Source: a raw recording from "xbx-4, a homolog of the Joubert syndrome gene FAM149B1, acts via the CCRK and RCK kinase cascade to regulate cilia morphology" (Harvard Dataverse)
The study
The authors study XBX-4, the worm homolog of the Joubert syndrome protein FAM149B1, by filming GFP-tagged XBX-4 in sensory cilia of live wild-type worms and dyf-18 mutants (DYF-18 is the worm CCRK kinase). The collection covers AWA, amphid (head) and phasmid (tail) cilia and was made for kymographs and particle velocity measurements. All recordings were deposited, including those filed as not moving or discarded, so particle movement should not be assumed.

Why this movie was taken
It is one of the wild-type phasmid recordings, showing the tail of a live worm. Grey is XBX-4::GFP, expressed from the xbx-4 promoter (promoter and tag order inferred from the file name). Dendrites and tissue autofluorescence may also be in the field. Single plane, one channel (488 nm), 512 x 512 px, 0.133 µm per pixel; 237 frames, 0.301 s apart, 0 to 71.0 s. No stimulus is recorded; age, immobilisation and body orientation are unknown. Smoothed, fixed contrast with gamma 0.5 (brightest spots may clip), no bleach correction. The stack was probably motion-aligned: shifting black edges and whole-image jumps or rotations can be artefacts.

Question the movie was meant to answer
Where is XBX-4::GFP in wild-type phasmid cilia, and does any of it move along them; if so, in which direction and how fast?

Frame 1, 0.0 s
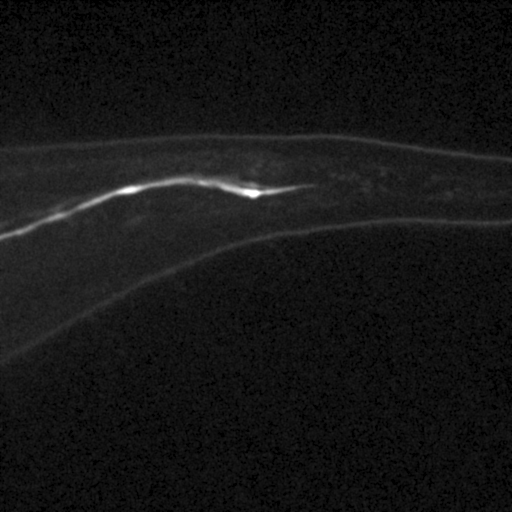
The phasmid neurons PHA and PHB are chemosensory cells of the tail, each sending a dendrite backward to a cilium exposed to the outside through a small opening in the cuticle. Intraflagellar transport (IFT) builds and maintains such cilia. In other C. elegans work, kinesin-II and OSM-3 carry trains tipward at about 0.7 µm/s in the middle segment, OSM-3 alone runs at about 1.2 µm/s in the distal segment, and dynein-2 returns them to the base. The experiment asks whether XBX-4 travels with this machinery. At 0.3 s per frame, a train would advance only a few tenths of a micrometre between frames.

Here XBX-4::GFP fills a dendrite, or closely bundled dendrites, running toward the narrowing tail. It is strongest at a swelling that is probably the ciliary base, where proteins gather before entry. Beyond it, a dimmer process tapers over roughly 8 µm, a plausible length for a phasmid cilium, so XBX-4 appears to enter the cilium. A second bright swelling lies about 16 µm back along the dendrite and could be a varicosity, a cargo cluster or overlapping dendrites. Faint signal beside the base may belong to the partner neuron. A single frame cannot separate moving XBX-4 from a static or diffusing pool.

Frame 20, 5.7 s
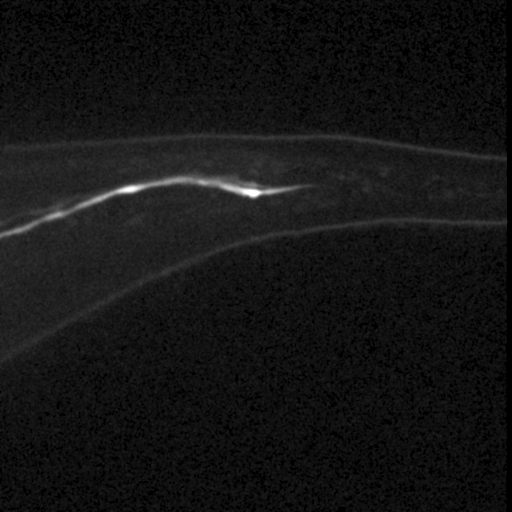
XBX-4 keeps the same overall distribution over these 5.7 s, yet part of it is already travelling toward the tip. The probable ciliary base stays the brightest site and the tapering cilium keeps its roughly 8 µm length. No isolated particle stands out, but a stretch of the cilium holding slightly more XBX-4 than its surroundings leaves the first micrometre or two and reaches about 4 µm from the base by the end of the interval, at about 0.5 µm/s. That is the pace expected where kinesin-II pulls trains through the first part of the cilium; in other C. elegans work, trains run at about 0.55 µm/s when kinesin-II works without OSM-3 (PMC3112216). The wave rides on a much larger pool of XBX-4, which is held, diffusing, or spread over many small trains.

The dendritic swelling stays about 16 µm from the base. A cargo cluster carried at about 1 µm/s would have shifted by several micrometres, so this favours a fixed varicosity, a paused cluster or overlapping dendrites. The faint specks beyond the ciliary tip also stay roughly in place and are probably tissue autofluorescence rather than ciliary XBX-4.

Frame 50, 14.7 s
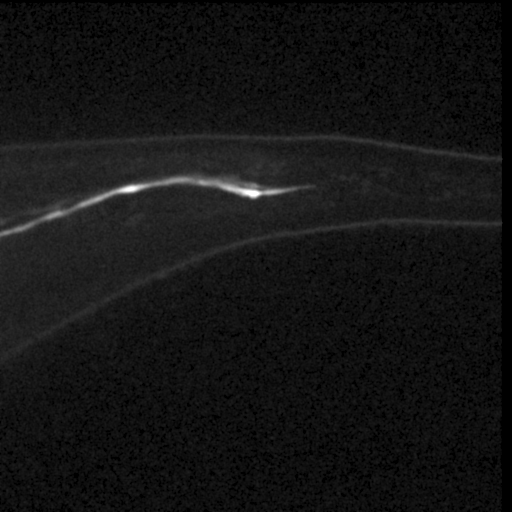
XBX-4 keeps the same steady distribution for another 9 s: it is concentrated at the probable ciliary base and fades along a cilium that stays about 8 µm long. The enriched stretch that was part-way along the cilium carries on into its outer half, passing about 6 µm from the base near 8.4 s, faster than over the first few micrometres. A gain in speed along the way is what a handover from kinesin-II to the faster OSM-3 would produce, though no motor is labelled here. The traffic after it is weak: a faint tipward drift near 1 µm/s, with no further wave that stands out from the pool. XBX-4 therefore does move, but in small amounts compared with what stays in the cilium.

The dendritic swelling has now held its place, about 16 µm from the base, for nearly 15 s, which further favours a fixed varicosity or overlap over moving cargo. A thinner strand beside the base stands out slightly better, probably because a small focus shift brought the partner neuron's dendrite or ciliary base into view: the dendrite has slid by about half a micrometre relative to the cilium, so the worm is settling. This supports two bundled phasmid dendrites, rather than new XBX-4 arriving there.

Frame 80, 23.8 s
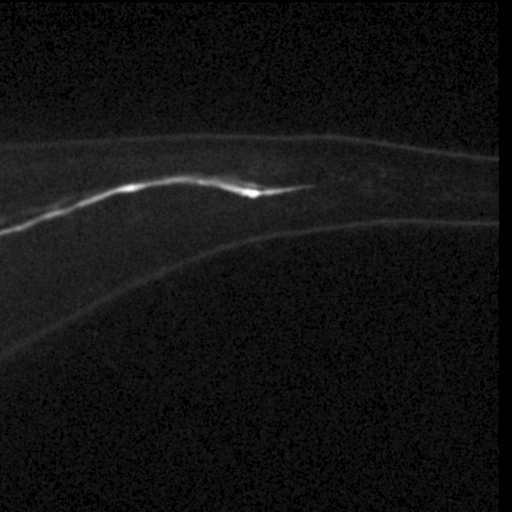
XBX-4 now travels along the cilium in one of the clearest waves so far. A stretch carrying roughly a tenth more XBX-4 than its surroundings starts about 1 µm beyond the base near 15 s, passes 2.5 µm near 18.4 s and reaches 6.5 µm near 22.9 s, followed by a stretch carrying less. Its speed rises from roughly 0.5 µm/s to about 0.9 µm/s, as in phasmid cilia where motors speed up after crossing the transition zone (PMC11043347). IFT trains carrying XBX-4 are the simplest explanation, since diffusion would spread a local excess rather than move it in one direction.

The last 1 to 2 µm of the cilium is about a fifth brighter than in the previous interval, while the rest of the cilium hardly changes. Delivery could contribute, but a small tilt as the worm settles is likelier. The lasting fade toward the tip need not mean active exclusion: in other C. elegans work, the middle segment's doublet microtubules give way to singlets in a thinner distal segment, so even an evenly spread protein would probably look dimmer there.

The dendritic swelling stays put, further favouring a fixed varicosity or overlapping dendrites.

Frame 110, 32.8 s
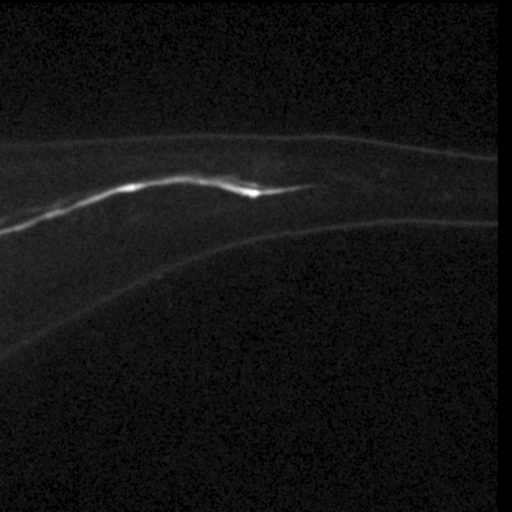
XBX-4 remains in the same steady distribution through this interval: it is concentrated at the probable ciliary base and tapers along a cilium still about 8 µm long. Tipward traffic is weaker now, with a faint drift near 1 µm/s and no single strong wave. By 33 s, a train moving at the usual IFT speeds could have travelled from base to tip about three times, yet the cilium shows no steady filling or emptying beyond a general slow fade, probably bleaching. XBX-4 carried outward must therefore be nearly matched by return, diffusion or loss, or be small beside the resident pool. Such unevenness would follow if trains leave the base irregularly or carry different loads.

A dim second strand beside the main dendrite, on the side toward the cell bodies, stands out a little better now. Together with the strand beside the base, it fits a partner phasmid dendrite running in the same bundle. The main dendrite there has faded while the second strand has not, so a small focus change is likelier than XBX-4 arriving. The dendritic swelling remains fixed about 16 µm from the base.

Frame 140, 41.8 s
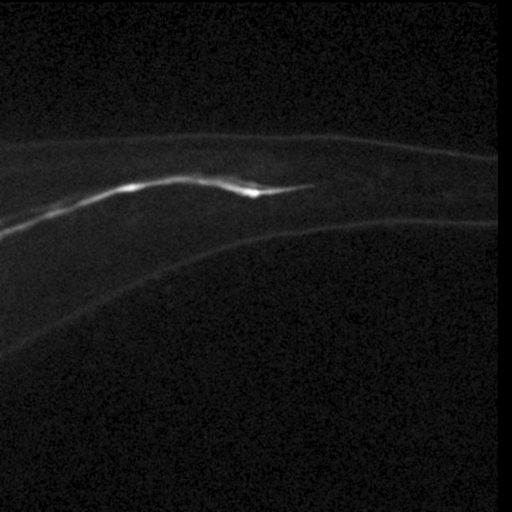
XBX-4 stays in the same steady state: over these 9 s it remains concentrated at the probable ciliary base and graded along a process still about 8 µm long, with no build-up at the tip and no shortening beyond noise. Tipward movement is too faint here to tell from noise. Instead, the small fluctuations along the cilium show a weak drift back toward the base at more than 1 µm/s, in the range of dynein-2 return traffic in other work, about 1.1 to 1.35 µm/s (PMC3112216). It is near the limit of detection, so I take it only as a hint that XBX-4 also rides trains home.

The thinner strand beside the base still converges on the tapering process. In C. elegans, the PHA and PHB cilia of one side share a channel formed by sheath and socket cells, so this process may be two overlapping cilia. Trains in one could then be blurred by signal from the other, and crossing outward and returning trains would partly cancel.

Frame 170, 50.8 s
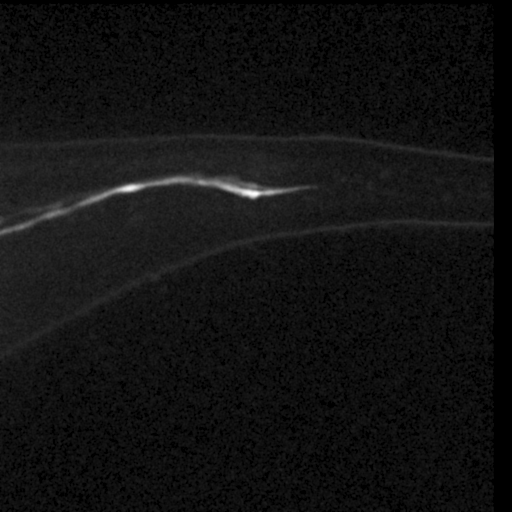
XBX-4 remains in the same steady state through 51 s, concentrated at the probable ciliary base and thinning along a cilium that still reaches about 8 µm. Just after the interval opens, at 42.1 to 42.4 s, the worm makes a brief movement: the dendrite toward the cell bodies blurs for two frames while the base and cilium stay nearly still, and it is sharp again by 42.7 s. The neuron's pattern of XBX-4 is unchanged afterwards, so this was a body movement rather than a change in the neuron. A modest tipward wave leaves the first micrometre of the cilium near 41.5 s, but overall traffic in this interval is hard to tell from noise.

The second, dimmer strand toward the cell bodies, which has run 1 to 2 µm from the main dendrite before merging with it, can now be told apart closer to the merging point and is brighter relative to it. This strengthens the case for two phasmid dendrites joining one bundle, probably PHA and PHB. The main dendrite fades while the second strand holds its brightness, so a focus change is likelier than XBX-4 arriving. The dendritic swelling stays fixed nearer the tail tip than this gap.

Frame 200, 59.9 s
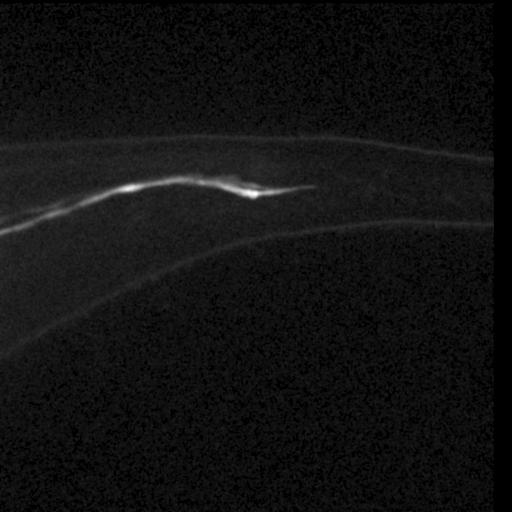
XBX-4 again shows clear tipward traffic beneath a steady overall pattern. It stays concentrated at the probable ciliary base and thins along a process, perhaps two overlapping cilia, that still reaches about 8 µm beyond it, but the small rises and dips along that process advance toward the tip at about 0.6 µm/s. One enriched stretch enters from the first micrometre near 57 s. The tip gains no lasting signal, so what arrives there must leave again, by return trains or diffusion, or be a small fraction of what is already present. The dendritic swelling holds its place.

The base pool would suit a protein that waits there to load onto assembling trains: in phasmid cilia, motors and cargo diffuse at the base and are captured there before departure (PMC11043347). Trapping or a thicker base would look the same. In other work, patient cells with defective FAM149B1 have abnormally long cilia and IFT proteins building up at their tips, which links this protein family to IFT control.

The second strand toward the cell bodies remains separated from the main dendrite by the narrow gap, which supports two dendrites joining one bundle rather than a passing XBX-4 cluster.

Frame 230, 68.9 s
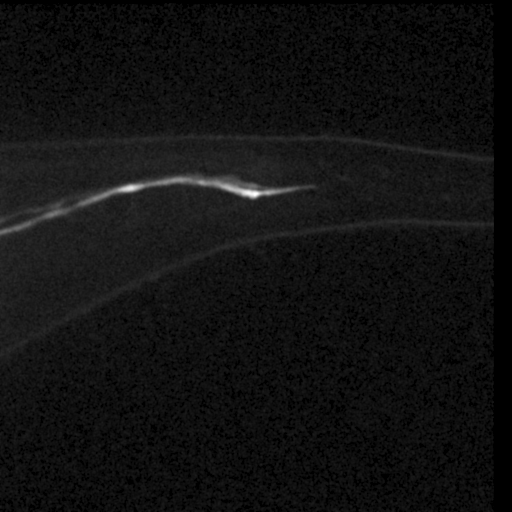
XBX-4 transport is at its clearest here, seen as a gap in the traffic. A stretch of cilium carrying about a tenth less XBX-4 than usual lies about 1.5 µm beyond the base at 62.3 s, then passes 2.5 µm near 64 s and 4.5 µm near 67.4 s, with fuller stretches before and after it. Its speed is about 0.6 µm/s. A moving gap is expected if XBX-4 leaves the base on trains and the supply pauses or lightens for a few seconds; a focus change would dim the whole cilium at once, and the dendrite shows no matching tipward drift.

The overall pattern is otherwise close to that at the start: brightest at the probable ciliary base, present all along the dendrites, and thinning along one or two overlapping cilia of about 8 µm. Most of it has slowly faded, probably by bleaching. The dendritic swelling has stayed in place for almost 69 s, which makes a cluster in steady transport very unlikely. The strong dendritic signal also shows that XBX-4 is not confined to cilia, although overexpression from the transgene could contribute. Bleaching part of the cilium would test how much of the resident XBX-4 exchanges with the moving fraction.

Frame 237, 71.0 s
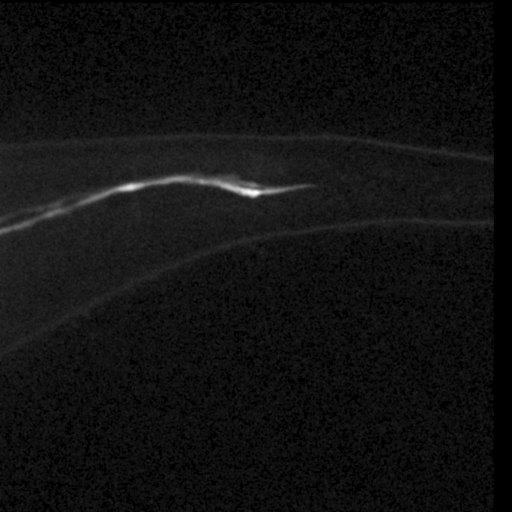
The stretch of cilium low in XBX-4 now finishes its run toward the tip, reaching about 6.5 µm from the base near 69.5 s. It crosses the outer part faster than the inner part, close to 1 µm/s, as expected if OSM-3 takes over from kinesin-II toward the distal segment. Even at steps of a few tenths of a micrometre per frame, no bright, separate cluster stands out; the transport appears as small rises and dips on a large pool. That fits many small XBX-4 loads, or trains from two overlapping cilia, better than rare conspicuous ones.

The probable ciliary base stays brightest, and the signal still thins along about 8 µm of cilium. The thinner strand beside the base and the dendritic swelling also hold their places, consistent with a partner neuron and a fixed varicosity or overlap. Most visible XBX-4 at any moment therefore probably belongs to a retained or diffusing pool, or to trains too close together to resolve, while a smaller part shows as directed movement toward the tip.

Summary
The phasmid neurons PHA and PHB sense chemicals through cilia at their dendrite endings, which IFT motors build and maintain in other C. elegans work. Here XBX-4::GFP fills the dendrites, concentrates at a probable ciliary base, and enters a tapering process about 8 µm long that may be two overlapping cilia. This overall pattern persists from 0 to 71.0 s while most of the signal slowly fades, probably by bleaching. Within it, small rises and dips of about a tenth travel toward the tip, most clearly an enriched stretch at 15 to 23 s and a depleted one at 61 to 70 s. The outermost 1 to 2 µm brightens modestly in the first 24 s and then holds, probably because the worm tilts slightly as it settles. A brief body movement blurs the dendrite at 42.1 to 42.4 s without changing the pattern. A dendritic swelling stays about 16 µm from the base throughout. A thinner strand beside the base and a second strand toward the cell bodies are present from the start and become easier to see; both fit a partner neuron.

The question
The movie answers this in large part. XBX-4 lies along the dendrites, strongest at the probable ciliary base, and weaker along the cilium toward its tip. The signal dips about 1.2 µm beyond the base and rises again near 2 µm, as a narrow transition zone would give, but without a marker those assignments rest on shape and position. Some XBX-4 moves along the cilium toward the tip, at about 0.5 µm/s in the first few micrometres, 0.7 µm/s in the middle and 1.0 µm/s in the outer part. This resembles IFT, which runs at about 0.75 to 0.8 µm/s in the middle segment and 1.2 µm/s in the distal segment (PMC3112216). The neighbouring dendrite and tissue show no such drift. Confidence in tipward movement is high; the speeds are averages over perhaps two cilia, not counts of single particles. Return movement at roughly 1 to 1.8 µm/s is only weakly detected, so its speed is uncertain. The movie cannot say what fraction moves.

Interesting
1. XBX-4 gains speed along the cilium. It could ride trains handed from kinesin-II to OSM-3, or bind a motor directly. Confidence in the gain is moderate, and confidence in the carrier is low. Two-colour imaging with an IFT marker, and kinesin-II or osm-3 mutants, would separate these.

2. Transport is uneven: a depleted stretch travels from near the base at about 61 s to the outer cilium by about 70 s. Loading at the base may have paused, or trains may have left with less XBX-4. Confidence in the moving gap is high, but confidence in its cause is low. Filming an IFT protein together with XBX-4 would show whether trains or only their loads were missing.

3. XBX-4 stays enriched at the probable ciliary base for 71 s. It could be docked or waiting to load, but a thicker base could also look brighter. Confidence in the enrichment is moderate, because the base may clip; confidence in its meaning is low. A transition-zone marker, a volume-filling fluorophore and photobleaching recovery would test this.

4. The dendritic swelling stays fixed, unlike cargo in steady transport. It could be a varicosity, an anchored XBX-4 cluster or overlapping dendrites. Confidence that it is stationary is high, but confidence in its identity is low. A membrane marker and z-stacks would show whether the dendrite widens there.

